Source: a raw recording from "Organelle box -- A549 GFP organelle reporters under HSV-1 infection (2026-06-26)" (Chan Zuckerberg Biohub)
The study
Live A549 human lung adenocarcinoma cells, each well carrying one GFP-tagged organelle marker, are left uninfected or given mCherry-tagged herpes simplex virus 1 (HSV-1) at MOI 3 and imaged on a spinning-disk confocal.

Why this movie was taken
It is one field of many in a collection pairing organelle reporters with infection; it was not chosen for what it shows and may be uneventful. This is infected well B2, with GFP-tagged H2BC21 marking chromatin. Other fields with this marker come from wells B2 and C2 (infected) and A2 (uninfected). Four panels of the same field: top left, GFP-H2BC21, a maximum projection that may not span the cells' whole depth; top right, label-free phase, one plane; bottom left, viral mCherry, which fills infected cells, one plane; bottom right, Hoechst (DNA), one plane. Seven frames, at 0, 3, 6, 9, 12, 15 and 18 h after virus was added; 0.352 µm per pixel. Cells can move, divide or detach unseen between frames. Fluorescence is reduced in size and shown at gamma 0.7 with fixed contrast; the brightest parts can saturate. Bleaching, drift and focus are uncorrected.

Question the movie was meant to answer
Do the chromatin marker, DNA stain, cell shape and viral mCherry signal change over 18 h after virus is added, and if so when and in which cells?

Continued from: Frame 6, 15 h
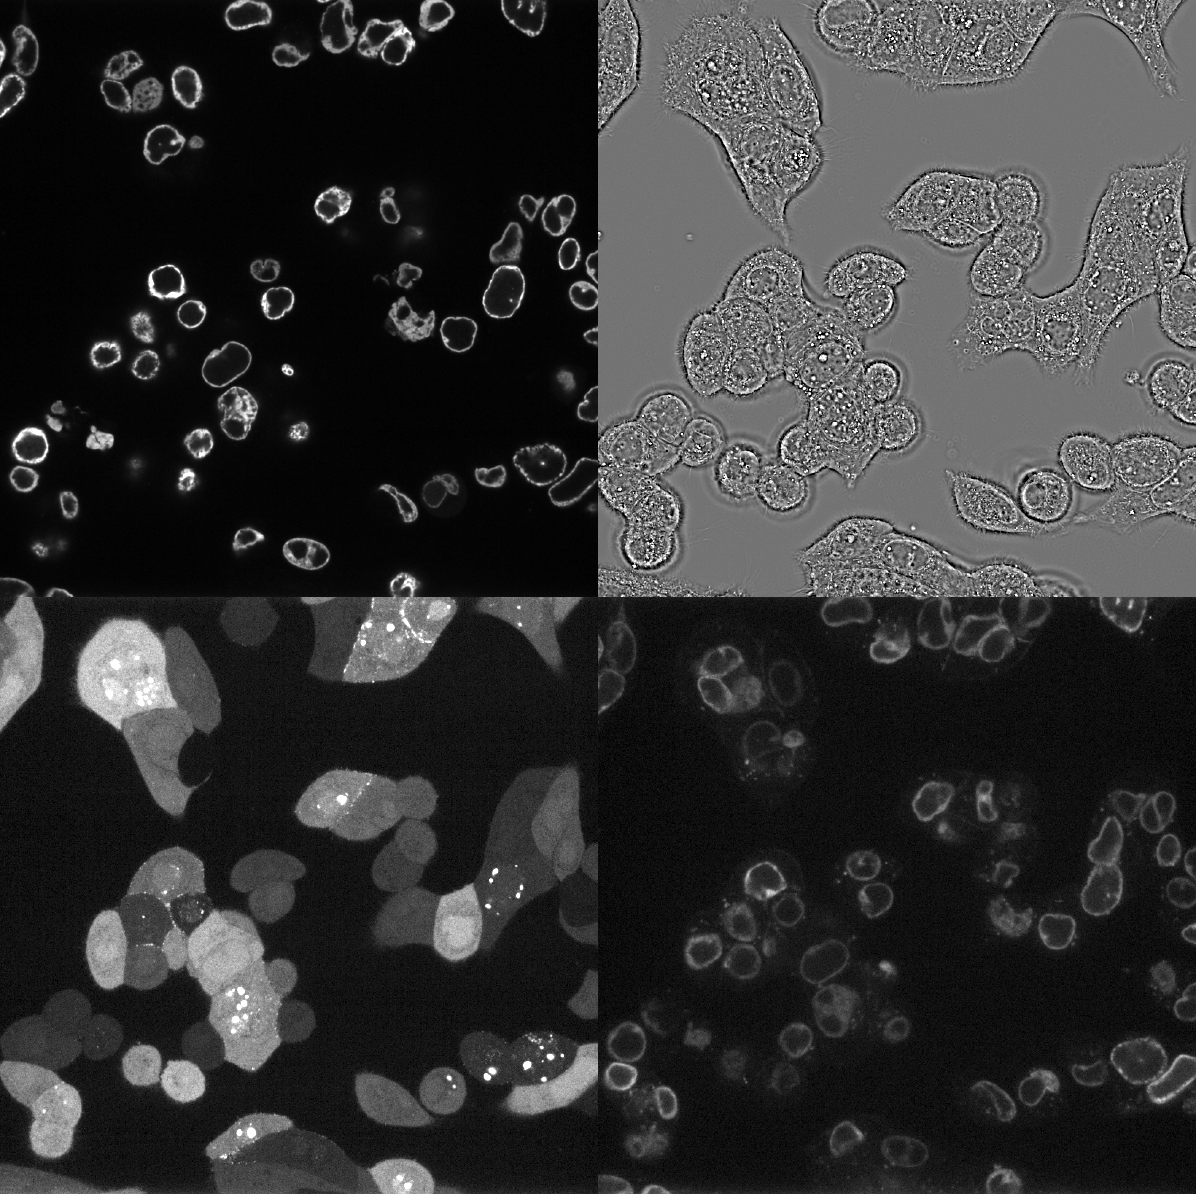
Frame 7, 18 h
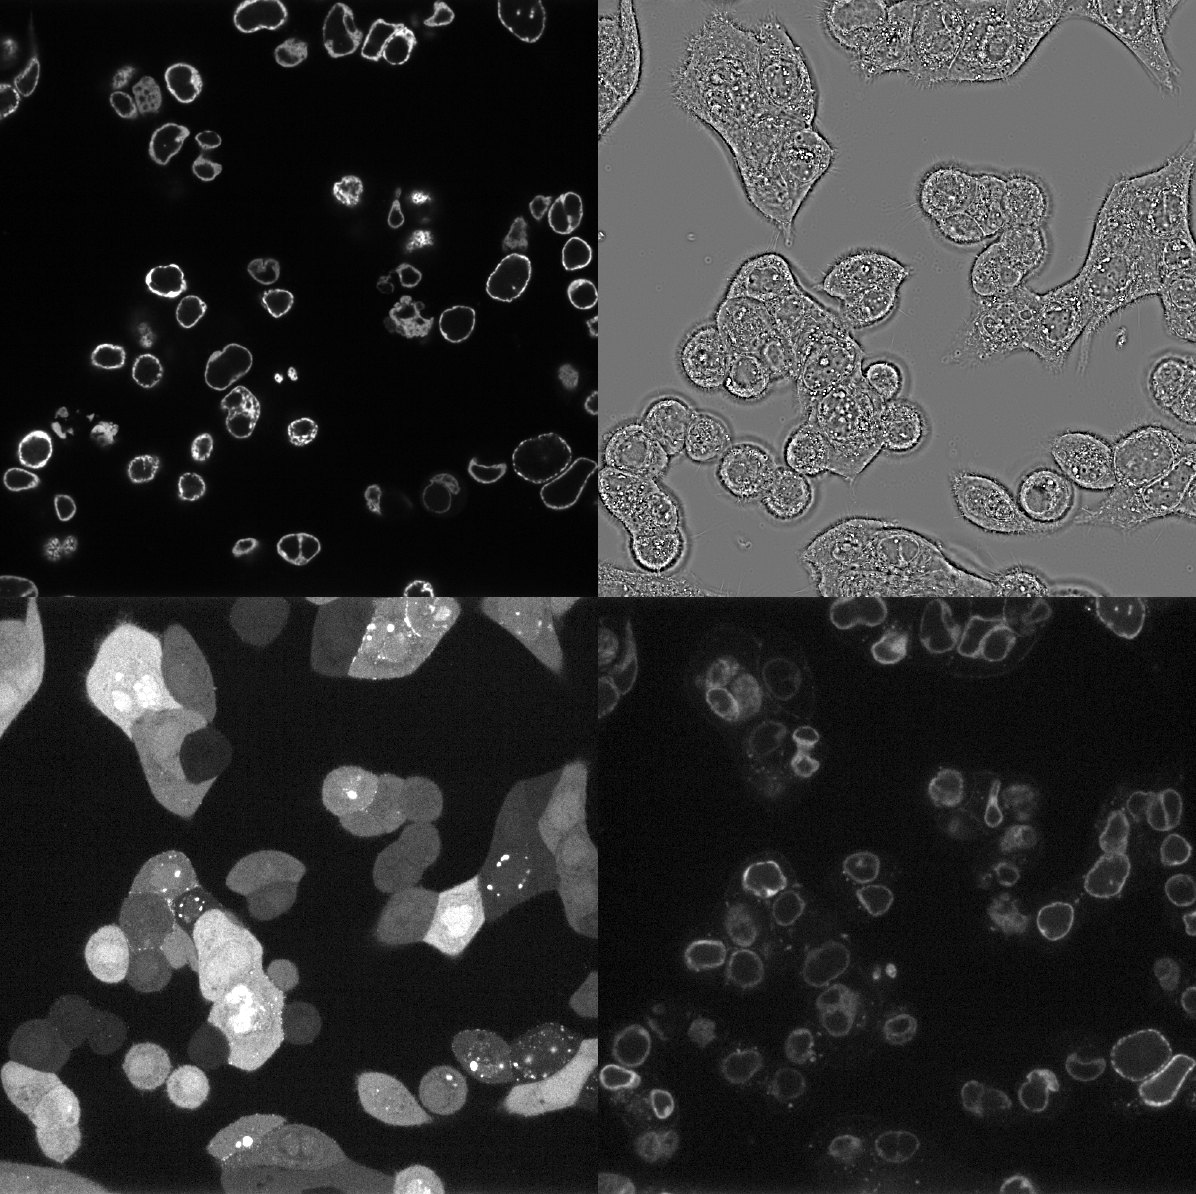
Infection has now reached essentially every cell that can be judged, including the holdout beside the upper-left pair: its rounded body is faintly mCherry-positive and holds two small, apposed chromatin bodies with dark interiors. These could be two nuclei or lobes of one. Secondary spread from its infected neighbours or slow primary infection could explain its delay of more than 15 h.

Early and mid-stage cells still accumulate viral product, notably the bright right-hand cell, whose nucleus exceeds its cytoplasm. In the upper-left and lower central-island cells, the intranuclear bodies now run together into bright masses over the nuclei. Display saturation there hides whether they fused, and the chromatin of the upper-left nucleus is still honeycombed, so its compartments have not fully merged. A lower-right cell instead shows smaller, dimmer bodies within its hollow nucleus, perhaps through dispersal or focus.

Rounding also continues late: a spread, punctate upper-central cell has retracted. Beside the central island, a small rounded cell that retains mCherry now shows two dense chromatin bodies where one compact body was seen before. That may be apoptosis-like nuclear breakdown, but the cell is intact and its nucleus may be only partly captured. Most other nuclei remain as rims, without widespread lysis.

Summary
HSV-1 uses the nucleus to transcribe and copy its DNA. Here, viral mCherry reports expression and GFP-H2BC21 shows the host chromatin's response. At 0 h, chromatin was textured and mCherry undetectable. By 3 h, a few cells expressed mCherry, and at three upper sites nuclei were hollow, with histone and DNA confined mainly to a rim. At 6 h about a third of nuclei lay in positive cells, some nuclei held separate voids, and many cells had rounded into clusters. By 9 h about three quarters were positive but only a third were hollow; by 12 h over half were, as expected if replication compartments expand and merge [PMC6832731], though no viral DNA or protein marker confirms this. From 12 to 15 h, mCherry accumulated inside hollow nuclei, partly as growing round bodies within them. By 18 h nearly every assessable cell was positive, including a holdout still dark at 15 h; secondary spread or slow primary infection could explain it. Most cells stayed attached and kept mCherry, arguing against mass lysis; no nucleus can be called dying with confidence.

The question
Yes, all four readouts change. Chromatin and DNA stain shift together to nuclear rims, first in early mCherry-positive cells at 3 h, then widely between 9 and 15 h. mCherry follows a similarly staggered course, but its brightness does not predict chromatin state: some dim or negative cells have hollow nuclei. Rounding is widespread by 6 h and tracks mCherry poorly; a few cells re-elongate, but covered area falls from about 78% to 60% by 9 h and stays there.

Two uninfected fields of one well show no mCherry, no sustained hollowing, continuing mitoses and growing coverage, so hollowing and retraction go with infection. No mitotic figure was recognised here after 0 h and nuclear number stayed near 40, consistent with halted division. Hoechst dimming occurs in uninfected fields too, so by 18 h its overall loss is not specific, though it fell faster by 6 h in infected ones. Field H2BC21 signal fell by more than half in infected fields and rose in uninfected ones; rounding out of the imaged depth may contribute. Three-hour gaps limit timing and cell tracking.

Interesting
1. Nuclei that appear to share the upper-left cell's cytoplasm respond separately. At 6–9 h one is hollow while others remain textured; at 15–18 h one is still honeycombed beside a rim, yet mCherry bodies fill its holes, so viral product accumulates there without full merging. Compartment growth may be decided nucleus by nucleus. Moderately sure; overlapping or fused cells are the main alternatives. Test with a membrane marker, z-stacks and ICP8 staining.

2. Many of the large mCherry bodies lie inside nuclei, in space chromatin vacated, while finer puncta line certain infected-cell contacts from 9 h. The bodies could be compartments or aggregates of tagged viral protein; some fluorescent capsid-protein fusions aggregate in nuclei [PMC3432071], but this virus's tag is unstated. Puncta at contacts may be viral cargo, yet the best candidate recipient was already hollow at 12 h, before its mCherry rose. Sure of nuclear location in the upper-left cell, unsure of identity. Test with capsid, glycoprotein and ICP8 markers, plus z-stacks.

3. Some cells round before clear mCherry, and central and lower-right cells later flatten or close up. Uninfected fields do not retract, so virus or its inoculum is the likelier trigger than handling. Moderately sure of local reversal, unsure of cause. Test UIV-inactivated virus wells with adhesion markers.

